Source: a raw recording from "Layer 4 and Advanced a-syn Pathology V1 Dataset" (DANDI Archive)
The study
Alpha-synuclein preformed fibrils, which seed Lewy-like aggregates, were injected into mouse primary visual cortex (V1). Neuronal calcium was imaged there in vivo, in layer 4 at 3-6 months after injection and, in another mouse line, at an advanced stage of pathology.

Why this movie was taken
It is one of many runs collected to follow activity across mice and months. This is a spontaneous run from live Scnn1a-Cre:GCaMP8s mouse 1001, 3 months after injection; the file does not say whether it received fibrils or was a control. GCaMP8s, mainly in layer 4 excitatory neurons, brightens when they fire; it does not label aggregates. Left: two-photon fluorescence, fixed contrast. Right: the same field as dF/F against each pixel's 30th percentile in this clip, black 0% to white +70%; fine speckle is noise and embossed edges are tissue motion. The clip covers 0-59.6 s in 150 frames, 0.4 s apart, each averaging 4 raw frames (10 Hz); it is an excerpt (raw frames 203-802 of 3000). Frames were rigidly aligned, smoothed and reduced in size. Scale, imaging depth and arousal state are not given; no stimulus is listed.

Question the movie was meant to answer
What spontaneous calcium activity, if any, occurs in this V1 field, where and when, and is any of it shared between cells?

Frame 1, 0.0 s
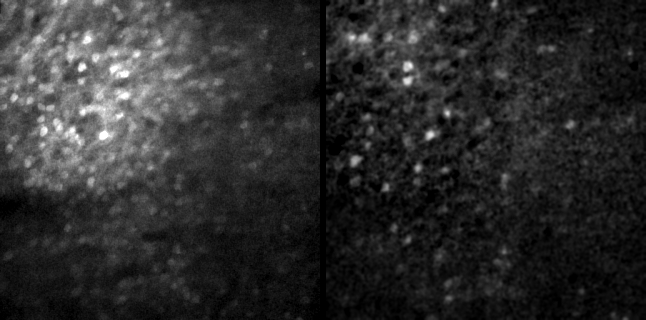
The tissue is visual cortex in a living mouse, where the labelled cells are mainly layer 4 excitatory neurons. In V1 generally, these cells receive visual drive from the thalamus, excite one another and are held in check by local inhibitory neurons, then pass activity on, largely to layer 2/3. When one fires, calcium enters through voltage-gated channels and binds GCaMP8s, so its soma brightens within a fraction of a second and fades more slowly. With no stimulus listed, this run asks what the circuit generates by itself: thalamic input, recurrent excitation and arousal could all contribute. Alpha-synuclein aggregates might disturb that balance, but this mouse's treatment is unknown.

The population is already sparsely active. Roughly a dozen somata stand clearly above their own baselines, including two close neighbours and scattered single cells, while most cells around them stay near baseline. The resting image shows many more cell bodies, packed into one bright, neuropil-rich territory; the dimmer remainder probably reflects weaker expression or a different depth or optical access, so its sparser signals need not mean quieter neurons. A few soma-sized spots sit below their baseline, perhaps cells that fire more later. Co-elevation in one frame cannot yet show shared activity, since decaying transients may have begun at different times.

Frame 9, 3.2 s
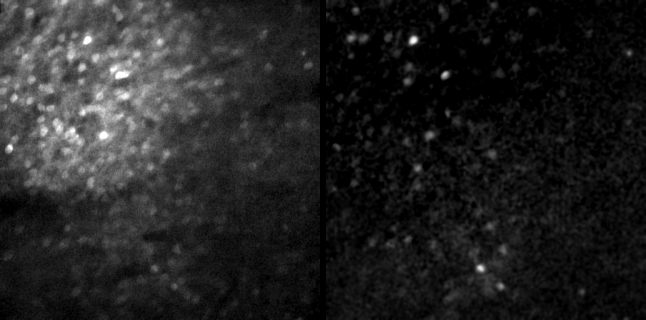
Individual neurons take turns rather than firing as one population. The two close neighbours that opened the clip are highest in the first 0.4-0.8 s, but then part ways: one loses half its signal by 1.2 s, its partner only by about 2.5 s, so the second probably added spikes before calcium extrusion and release from GCaMP8s won out. As they decline, a cell near them, only modestly active at first, becomes strongly active by 1.6 s and stays high, suggesting continued or repeated spiking. A cell far across the dim side peaks around 1.6-2.0 s and is nearly back to baseline by 3.2 s.

By 2.8 s another soma in the bright territory has switched on, and two nearby cells in the dim region appear together, so that dim tissue contains active neurons. The tissue jerks sideways at 2.0-2.8 s, so the pair's simultaneous onset is partly suspect, although common input could also align them. The diffuse signal rises by a comparable 10-15% in bright and dim tissue at 1.6-2.0 s and falls by 3.2 s. Sideways movement of under a soma's width cannot easily brighten the whole field, so shared neuropil activity is the better reading, with motion as a contributor.

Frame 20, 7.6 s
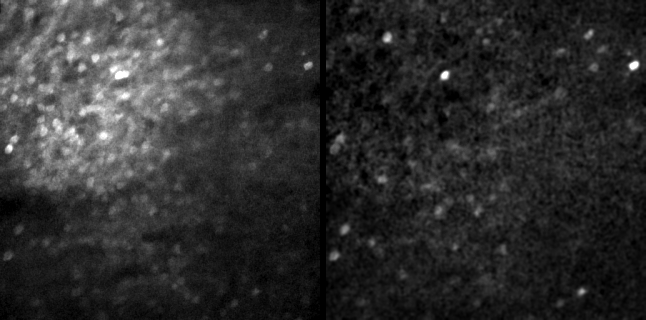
Activity keeps moving to new cells, but some neurons now fire repeatedly. In the bright territory, the soma strongest at 3.2 s fades steadily to near baseline by 7.6 s, as expected if its spiking stopped and calcium was cleared. One neighbour subsides by 4.8 s, surges from 5.2 s to a peak near 6.0 s, dips modestly at 6.8 s and recovers by 7.6 s, so it is probably firing in separate bursts. A second cell nearby starts rising at the same 5.2 s step and is high again at 7.6 s, a partial overlap that hints at common input but rests on few events.

In the dim tissue, the pair noted earlier fades mostly by 4.0 s. One cell turns on by 5.6 s and, after a small early fall, holds through 7.6 s. The far dim-side neuron that peaked at 1.6-2.0 s fires again, switching on sharply between 6.8 and 7.6 s. The diffuse signal is higher at 4.0 and 7.6 s and lowest at 4.8 and 6.4 s. The tissue stays in place throughout, so these swings probably reflect shared neuropil activity more than movement.

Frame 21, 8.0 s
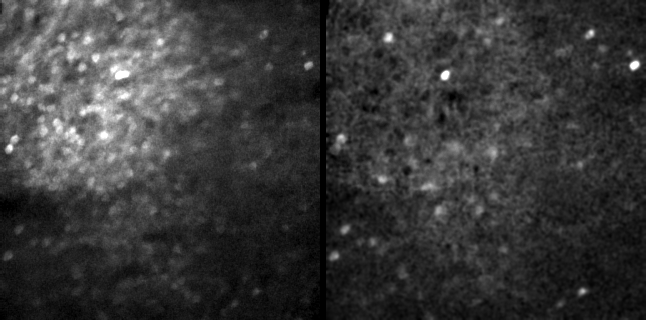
The same neurons stay active over this 0.4 s, and the main change is in the tissue between them. In the bright territory, the strongest soma and its active neighbour remain high. The cell far across the dim side that switched on by 7.6 s has not begun a clear decay. This fits continued spiking, or calcium not yet cleared and GCaMP8s not yet unbound.

The diffuse signal rises across the whole field, by a similar 5-8% of its resting level in bright and dim tissue. Several soma-sized spots do not follow it and now stand out as dark against their surroundings. That pattern fits neuropil, the dense mix of dendrites and axons, receiving or carrying shared activity that leaves many nearby cell bodies below firing threshold; in layer 2/3 of mouse V1 neuropil signals are likewise coherent over at least 200 micrometres while cells follow them weakly (PMC5519560). The tissue does not move measurably at this step, so displacement is an unlikely cause; a brief change in overall light level is harder to exclude. One such step does not establish a population spiking event.

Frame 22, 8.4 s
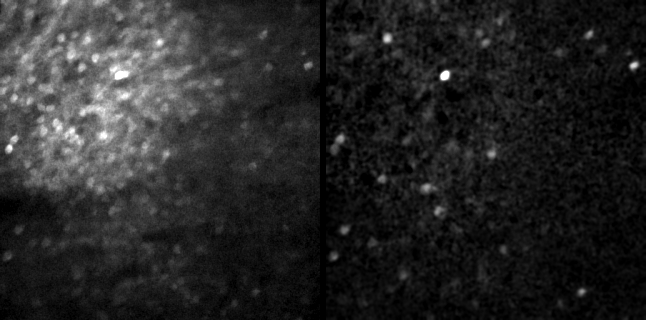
The diffuse signal collapses while the strongest neuron keeps its calcium high, so the two are separable. The tissue between cells darkens across the whole field within 0.4 s, by about 10% in the bright territory and slightly more in the dim tissue. That is faster than most somatic decays seen earlier, but GCaMP8s can lose half its signal in about 0.2 s in fly visual neurons (PMC10060165), so a brief pulse of shared neuropil activity could fall this fast. The arrangement of cells is unchanged across the step, which argues against tissue motion. Two cells low in the bright territory look more compact mainly because the haze around them has gone, so this is not evidence of new firing.

The strongest soma stays bright despite the lost background, which fits continued spiking or calcium not yet cleared. The far dim-side cell that switched on by 7.6 s now dims, as does another active cell near it; calcium clearance after spiking is likely, added to the loss of shared background. No new population event is evident.

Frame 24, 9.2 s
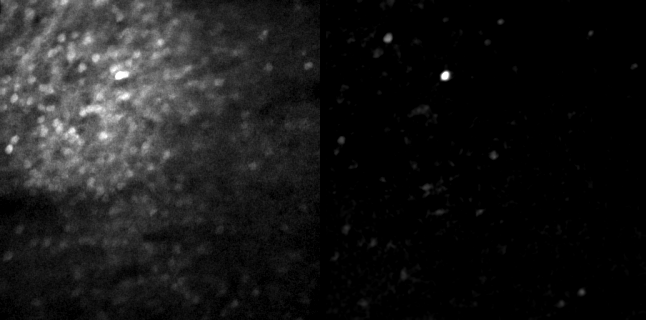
The active set narrows until one neuron dominates the field. The strongest soma in the bright territory keeps a high calcium signal while almost every other active cell dims, so it is probably still spiking; calcium from a single brief burst should be falling by now, although it sits at the top of the display range, where a partial decay would be hidden. A second cell in the same territory fades gradually but remains clearly active. The far dim-side cell that switched on by 7.6 s falls nearly to baseline, as does another active cell near it, consistent with spiking having stopped and calcium being cleared.

The tissue between cells also darkens, in both bright and dim regions and mostly by 8.8 s, to around 10% below its usual level. The cells keep their places and outlines, so this is not a shift of the imaging plane; a shared fall in neuropil activity is the better explanation, with a change in overall light level still possible. Because that background overlies every soma, the near-simultaneous dimming of many cells is weak evidence for coordinated silencing.

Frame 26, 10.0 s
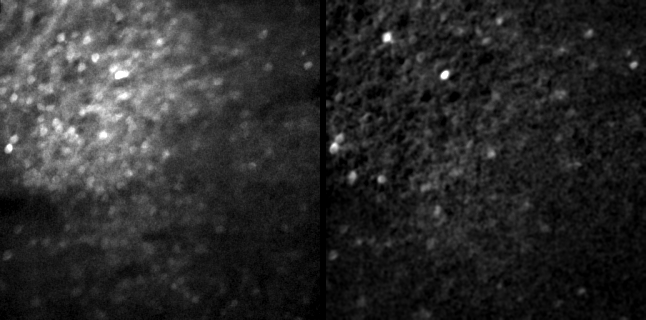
Several neurons join or rejoin the active set within 0.8 s, ending the period when one cell dominated. In the bright territory, the second cell, which had been fading, rises sharply between 9.6 and 10.0 s. A rise on top of an unfinished decay suggests renewed spiking. Near the lower margin, one soma begins to brighten by 9.6 s and a neighbour clearly joins by 10.0 s, while two adjoining cells farther along the edge also strengthen. Two cells far across the dim side are up earlier, by 9.6 s, so recruitment is loosely clustered rather than simultaneous. Common thalamic or recurrent drive could do this, but chance remains possible.

The tissue between cells brightens too, across the field by 9.6 s and further by 10.0 s, so wholesale silencing is unlikely and neuropil activity probably rebounds. However, the tissue also jumps sideways at 9.6 s, just as the first cells appear, so some weak signals may be cells brought into the plane. The strong compact somatic signals exceed that background, and those still rising at 10.0 s outlast the jump, so local firing is the better explanation for them.

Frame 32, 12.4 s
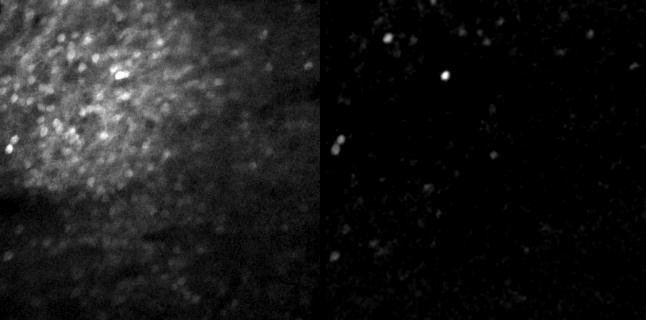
Calcium clears at different rates in different cells, so the cluster recruited around 10 s disperses instead of becoming a population burst. The strongest soma stays high throughout, which fits continued spiking. The second cell holds until about 10.8-11.2 s, then fades gradually, probably as its firing slows. Near the lower margin, one soma peaks at 10.4 s and largely clears within a second, while its neighbour lingers. The adjoining pair along the edge peaks at 10.4 and 10.8 s and then declines nearly in parallel. A cell bordering the dim region is clear by 10.4 s and persists to 12.0 s.

Two far dim-side cells fade by 11.2 s, then brighten together at 11.6 s. They were also up together at 8.0 s and near 10 s, so they are the best candidates yet for common input, although the background also rises at 11.6 s.

At 12.4 s nearly all tissue, dim and bright, drops by 10-14% within 0.4 s. The cells stay in place, so a shared fall in neuropil signal, or in overall light level, explains this better than movement. Local somatic signals persist through it, so it is not coordinated silencing of the active cells.

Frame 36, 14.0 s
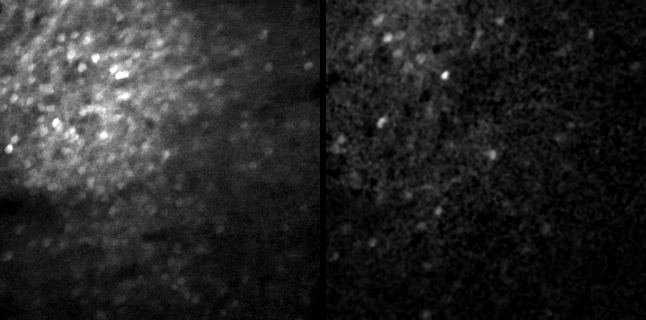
The cortex reactivates after about a second of low signal, and the clearest recruit is a neuron in the bright territory that was silent until now. It switches on between 13.2 and 13.6 s and holds to 14.0 s. Its soma rises far above the surrounding tissue, so new spiking is the best explanation. The cell bordering the dim region, active until 12.0 s, strengthens again by 14.0 s, so recruitment is again staggered and includes renewed firing.

The strongest soma stays high throughout. The second cell dips slightly by 13.2 s but remains active. Two adjoining cells at the edge of the bright territory clear at different rates, the lower mostly by 12.8-13.2 s and the other by 14.0 s, suggesting that their spiking ended separately.

The diffuse signal recovers at 13.6 s and climbs further by 14.0 s, most in the bright territory, where several weak somata near the second cell brighten too. No tissue displacement accompanies the recovery, and its stronger rise in one territory is not what a uniform change in light level would give. Renewed input to the neuropil there is therefore the likelier cause.

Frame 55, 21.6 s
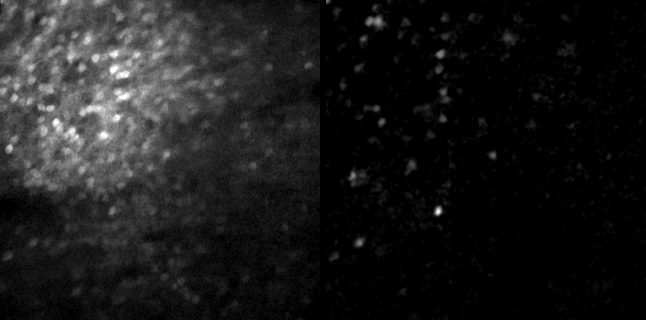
The active set changes over, and the best sign yet of local shared activity appears: several somata strung across the bright territory emerge from 19.2 s and are joined by another neighbour by 20.0-20.4 s. A strong neuron in the dim tissue steps up at the same 19.2 s moment, as do two or three others. The upper soma of the string is still high at 21.6 s while the lower ones decline, so their spiking probably ends separately. Common thalamic input or recurrent excitation could recruit such a group. The tissue makes no jump here, so motion is a weaker alternative, but this is a single episode.

Other neurons follow their own schedules. Of the two brightest somata at 14.0 s, one subsides by 17.6 s, while the other stays high to 17.6 s before declining. A cell at the lower edge of the bright territory is on by 15.2 s, and another far from it by 16.4 s; both last for seconds. The dim-tissue neuron strengthens by 15.2 s and stays bright through 21.6 s, probably by continued spiking. The cell bordering the dim region fades, then reactivates by 20.4 s.

At 21.6 s diffuse signal has fallen everywhere with the cells unmoved, so neuropil activity has probably dropped and leaves faint, decaying somata exposed; they are not a mass recruitment.

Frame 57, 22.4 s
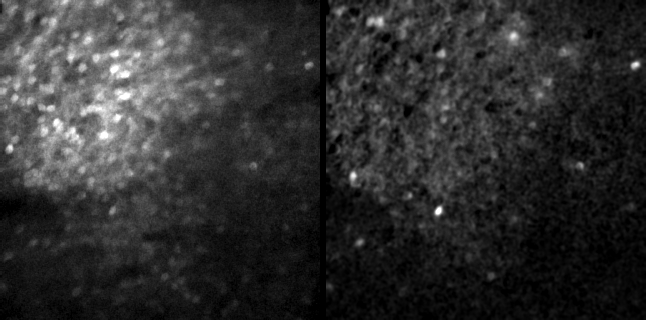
Separate neurons fire while the tissue between them rebounds. The far dim-side neuron of the opening seconds switches on again by 22.0 s and is stronger by 22.4 s. Its surroundings also brighten, by about a sixth, but its rise is several times larger and begins before the tissue moves, so new spiking is the best explanation. A cell at the lower margin of the bright territory strengthens over the same steps. One near the top becomes compact and bright only at 22.4 s, when the tissue starts to shift sideways, so its onset is less certain. Their rough overlap could reflect common input, but they are far apart and this is one episode. The persistent dim-tissue neuron stays high, while the cell bordering the dim region weakens.

The diffuse signal climbs in two steps, by a similar fraction in bright and dim tissue, leaving soma-sized spots dark. Neuropil activity without much somatic firing fits the first step, which comes without displacement. Most of the faint somata seen at 21.6 s lose contrast as this haze returns, so they were probably fading cells exposed by low background, with movement adding to the change at 22.4 s.

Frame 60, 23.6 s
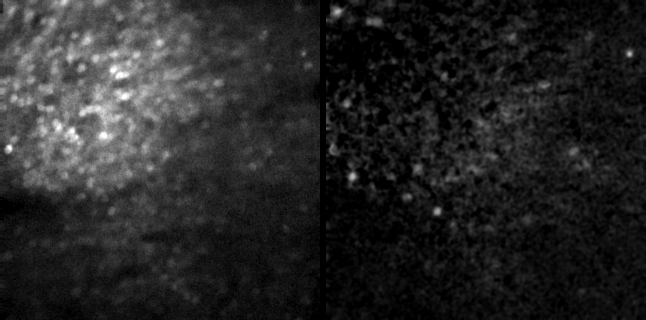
Two neurons at the lower margin of the bright territory and just below it keep high calcium while the tissue shifts around them, so their firing is the most secure signal here. One holds from 22.4 to 23.6 s; the other stays strong to 22.8 s, then dims, probably as spiking slows and calcium clears. A soma between them strengthens by 23.2 s, and another near the outer edge rises by 22.8 s; both weaken by 23.6 s. Brief, staggered firing could do this, but the whole tissue jumps sideways at 22.8 s, so cells entering and leaving the plane are as likely.

The neuron at the far edge of the dim side nearly vanishes by 22.8 s, and an adjacent soma stands out in the same step. That loss is faster than most earlier somatic decays and coincides with the jump, so the imaging plane probably shifted between neighbours. Its onset at 22.0 s preceded the movement and still fits real spiking. Diffuse signal meanwhile falls most deeply in the upper bright territory but partly recovers toward the dim border, which suits uneven tissue displacement better than shared silencing.

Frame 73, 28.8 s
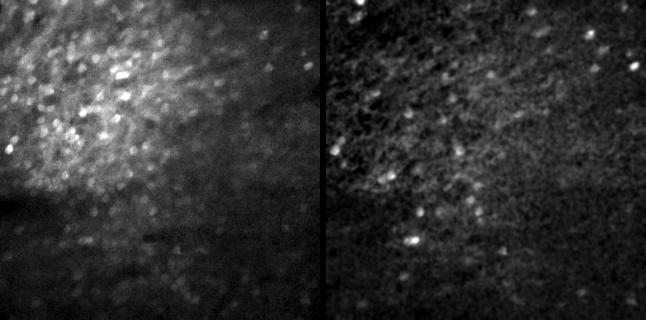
A group of neurons fires at 24.0-24.8 s, strongest at the outer edge of the bright territory and in its lower part, and clears cell by cell. The tissue shifts at 24.0-24.4 s, so the shared onset is uncertain, but the separate decays afterwards, in still tissue, look like real calcium transients. The inner cell is high to 25.6 s, halved by 26.4 s and largely faded by 27.2 s. The edge cell peaks near 26.4 s and remains elevated at 28.0 s, probably through longer spiking. A third soma, on by 24.4 s, peaks at 26.0 s and lasts to about 27 s.

Diffuse signal falls throughout the field at 26.4-27.2 s while cells keep their places, so neuropil activity has probably dropped; a few somata stay visible through it.

Then comes the broadest recruitment yet. Clearly active somata rise from about 6 at 27.6 s to 17 at 28.8 s: a neighbour of the inner cell, two far dim-side neurons, a cell or pair below the bright territory and several somata near its lower border. Diffuse signal rises by 10-20% with them. No abrupt jump of the tissue marks this rise, so common thalamic or recurrent input is plausible, but slower drift of the plane and chance remain possible.

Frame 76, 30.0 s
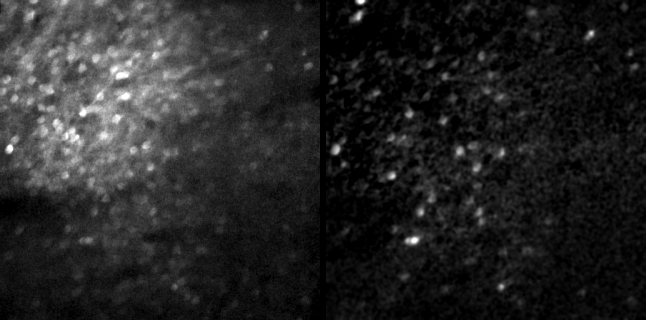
The broad recruitment continues, centred on the lower bright territory and the tissue just below it, where cells become active in overlapping but staggered fashion. One soma, already up at 28.8 s, strengthens by 29.2 s; a neighbour becomes clear by 29.6 s, and another emerges from a hazy band between cells to stand out as compact by 30.0 s. About twenty somata across the field are now clearly active, the most so far. They persist while diffuse signal falls, so local spiking is plausible, perhaps through shared thalamic or recurrent input. The tissue jumps sideways at 29.6 and 30.0 s, however, so cells that first appear then may simply have come into focus.

A nearby cell peaks at 29.2-29.6 s and then declines, whereas the active cell or pair below the territory stays high. The two far dim-side neurons diverge during the jumps: one nearly clears by 30.0 s, the other dips at 29.6 s and partly recovers. That divergence is therefore weak evidence against coupling. A separate dim-tissue soma switches on by 29.6 s.

Diffuse signal peaks at 28.8-29.2 s, then drops broadly by 29.6 s; here displacement and falling neuropil activity probably combine.

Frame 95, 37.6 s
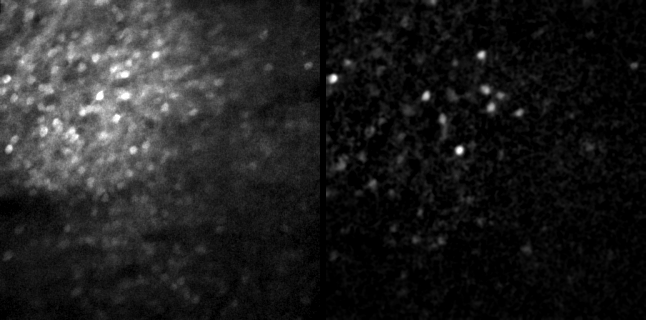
Activity hands over from neurons in the lower bright territory and below it to a new set spread across its middle and upper parts. Most of the group active at 30.0 s clears by 33.6 s, while the cell or pair below the territory declines more slowly, still modestly raised at 35.2 s; firing there probably ended at different times.

One member of the old group dims, then surges between 35.2 and 36.4 s and stays high. Its former partners do not return with it, which weakens the case for a tightly coupled group. A distant cell near the top, active since 30.4 s, strengthens over the same step, but an outer-edge neuron had already surged by 35.2 s, and a few somata toward the dim border build from 33.6 s. The two far dim-side neurons also leap together at 35.6 s, from near their surroundings to about 50% above them in one step, and fade over the next second or so. The tissue is still at that moment, so this repeat of their earlier overlaps strengthens the case for common input. Tissue motion follows at 36.4 s, yet the strong signals persist afterward, supporting renewed spiking. A faint streak below one soma may be its dendrite.

Diffuse signal falls at 32.4 s and again at 33.2-33.6 s with cells in place, favouring lower neuropil activity over a focal change.

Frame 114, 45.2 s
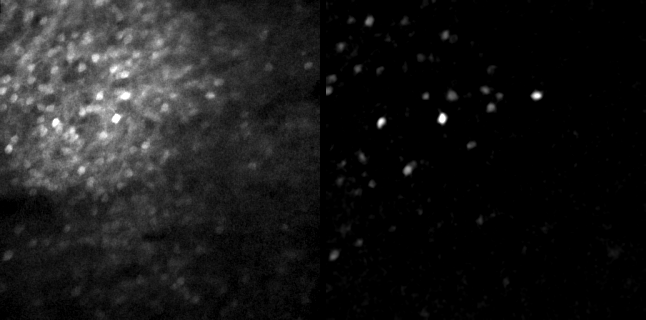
Several neurons switch on together at 41.6-42.4 s while older transients clear, a clear candidate for shared drive. The lower-territory neuron dominant at 37.6 s loses most of its calcium by 38.8-39.6 s, and the outer-edge neuron follows by 41.2 s, so their spiking probably stopped or slowed. Another soma surges at 38.0 s and stays high through 44.0 s, suggesting repeated spiking; the short spur on it may be a proximal dendrite.

A weakly active mid-territory soma and a cell toward the dim border both begin rising at 41.6 s, surge by 42.0 s and stay high to 45.2 s. At least three other somata, near the outer edge, the lower margin and the top, and a cell below the territory rise within the same 0.8 s. Cells keep their places and the background changes only modestly, so common thalamic or recurrent input is likelier than movement, though this is one episode and chance is not excluded. Another soma near the lower margin builds by 44.4 s.

The streak noted at 37.6 s lies below that mid-territory soma but fades as the soma peaks, weakening the dendrite reading. Diffuse signal falls at 42.8 s, rebounds, then falls again while strong somata persist; without displacement, neuropil activity is the likelier cause.

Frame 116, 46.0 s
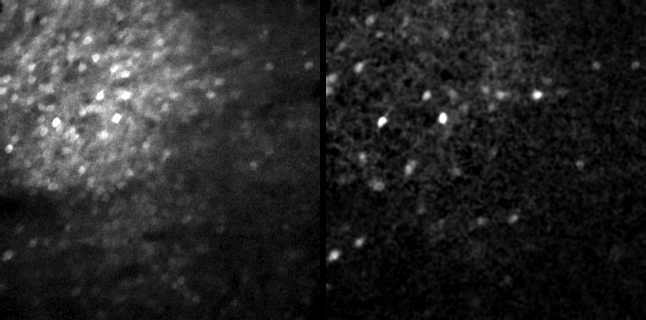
Three strong neurons keep firing, or have not yet cleared their calcium, while the tissue around them changes. The mid-territory soma and its counterpart toward the dim border remain high, so they have now overlapped for several seconds; this still amounts to one shared episode. A third soma, toward the outer side, also stays high, and the thin process leading from it stands out again by 45.6 s, probably a proximal dendrite carrying calcium or coming into focus.

A soma near these cells strengthens steadily through 46.0 s, as do two below the territory, which supports additional spiking. A ring-shaped cell near the lower margin emerges by 45.6 s; a dim nucleus surrounded by GCaMP-filled cytoplasm would look like this.

Diffuse signal rises in two steps, together and by similar amounts in the bright and dim tissue. The first step comes with the cells in place, so neuropil activity is its likelier source. At 46.0 s the tissue also shifts sideways slightly; several faint somata then appear in the dim region while many weak ones near the top and dim border lose contrast. That exchange favours movement over population recruitment.

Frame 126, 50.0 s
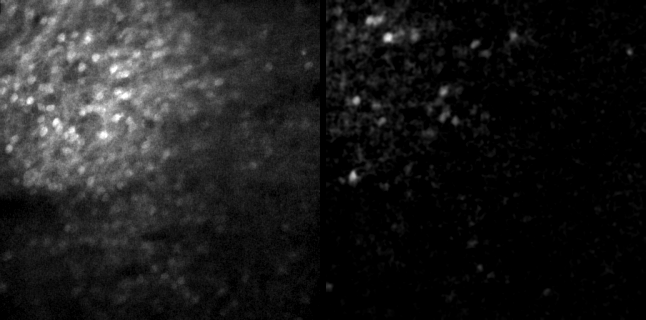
Activity hands over again: the neurons that dominated at 46.0 s clear, while others become active mainly toward the outer edge and top of the bright territory. The dim-border cell falls by almost half by 46.8 s and mostly by 47.6 s, but its mid-territory partner fades more gradually, mostly by 48.8 s. Their spiking probably ended separately, although the tissue moves just as the first one drops. The outer-side neuron stays strong to 48.0 s, then also clears; the pair below the territory does so somewhat earlier.

One outer neuron switches on by 47.2 s, stays high to 49.2 s and declines by 50.0 s, consistent with a burst followed by calcium clearance. Several somata near the top brighten by 49.2 s, and the strongest persists as diffuse signal falls by 50.0 s; local spiking is plausible there, perhaps with shared input.

This is the least stable stretch of the clip, with tissue jumps at 46.8, 48.8 and 49.6 s, so the abrupt onsets near 49 s should be read cautiously. A compact cell on the far dim side strengthens as its neighbour falls below baseline, and lower-edge neighbours exchange similarly, so changes in the imaging plane may explain both.

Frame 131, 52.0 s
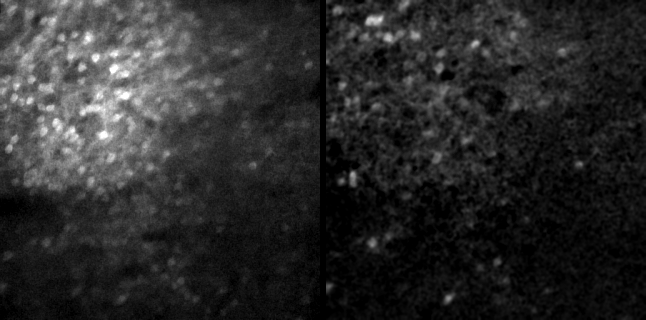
Active neurons change over while the neuropil signal rebounds. Near the top of the bright territory, the strongest soma holds to 50.4 s and then fades, probably as its spiking slows, while an adjacent pair stays elevated. A mid-territory cluster dims over about a second. The lower-edge outer neuron persists to 51.6 s and then weakens.

Below the territory, one neuron appears by 50.8 s, peaks around 51.2-51.6 s and begins to fade; another, well away from it, builds by 51.6-52.0 s. Both stand above tissue that changes little, so staggered local spiking is plausible.

Diffuse signal climbs from 51.2 s, most in the upper territory and toward the dim border, and little in the lower dim tissue. The tissue makes no jump here, so regional neuropil input fits better than movement. One soma brightens beside a matching dark spot, which could be slight drift or simply an inactive neighbour standing out against the haze. The compact far dim-side cell still visible at 50.0 s fades over about a second from 49.2 s. Such a gradual loss could be calcium clearance as well as settling of the plane.

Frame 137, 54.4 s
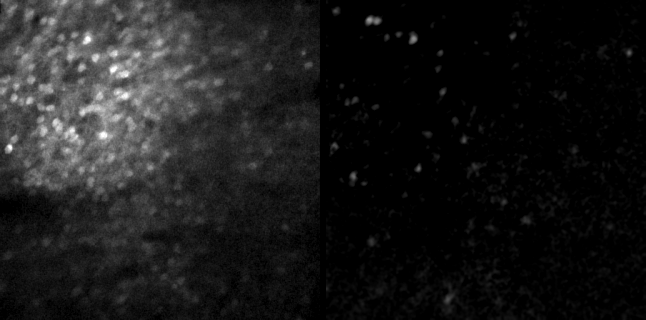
Neurons in the upper bright territory take over as older transients clear. A soma in its middle emerges by 52.4 s, stays strong from 52.8 to 53.6 s, then declines. The short oblique streak below it could be a proximal dendrite or a neighbouring cell. Near the top, the adjacent pair keeps its calcium high, probably through repeated spiking, and a nearby soma surges by 53.6 s. A cell toward the dim border and one at the far dim edge appear in the same step. Common input could align these three; the background rises then too, and the far-edge signal soon shifts to a neighbouring spot, so that cell is the least secure.

The two neurons below the territory fade gradually over the same two seconds, as expected if their spiking had slowed and calcium was being cleared.

At 54.4 s diffuse signal collapses within 0.4 s, by about 11% in the bright territory but only a few percent in the lower dim tissue. The cells stay in place, and so uneven a fall is not what dimmer illumination would give, so a regional drop in neuropil activity is the best explanation. Many compact somata remain visible because the haze around them has gone.

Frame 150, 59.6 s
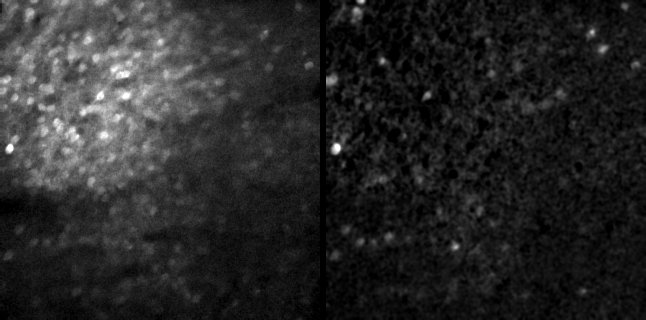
The population first falls quiet, then a few neurons restart, led by one at the outer edge of the bright territory. The adjacent upper pair fades through 56.0 s, when little stands above baseline anywhere, so its spiking has probably stopped. The cells keep their places, so this trough looks like a real low in both somatic and neuropil signals. The outer-edge neuron is weak at 56.8 s, then climbs through 58.0 and 58.8 s to the strongest signal at 59.6 s. It rises while its surroundings stay dark, so accumulating calcium from repeated spiking is the best explanation.

Two neurons below the territory are on by 56.8 s; one fades by 58.8 s while the other persists. On the far dim side, one soma appears by 56.8 s and a neighbour by 58.0 s, again staggered.

At 59.6 s diffuse signal rebounds field-wide, leaving soma-sized dark spots; neuropil activity probably contributes, but the tissue also jumps at this frame. Across the clip, sparse, shifting somatic firing is secure. Shared activity is suggested most strongly by the broad recruitment at 28.0-29.2 s, the joint surge at 41.6-42.4 s and the repeated overlaps of two far dim-side cells; none amounts to a population burst.

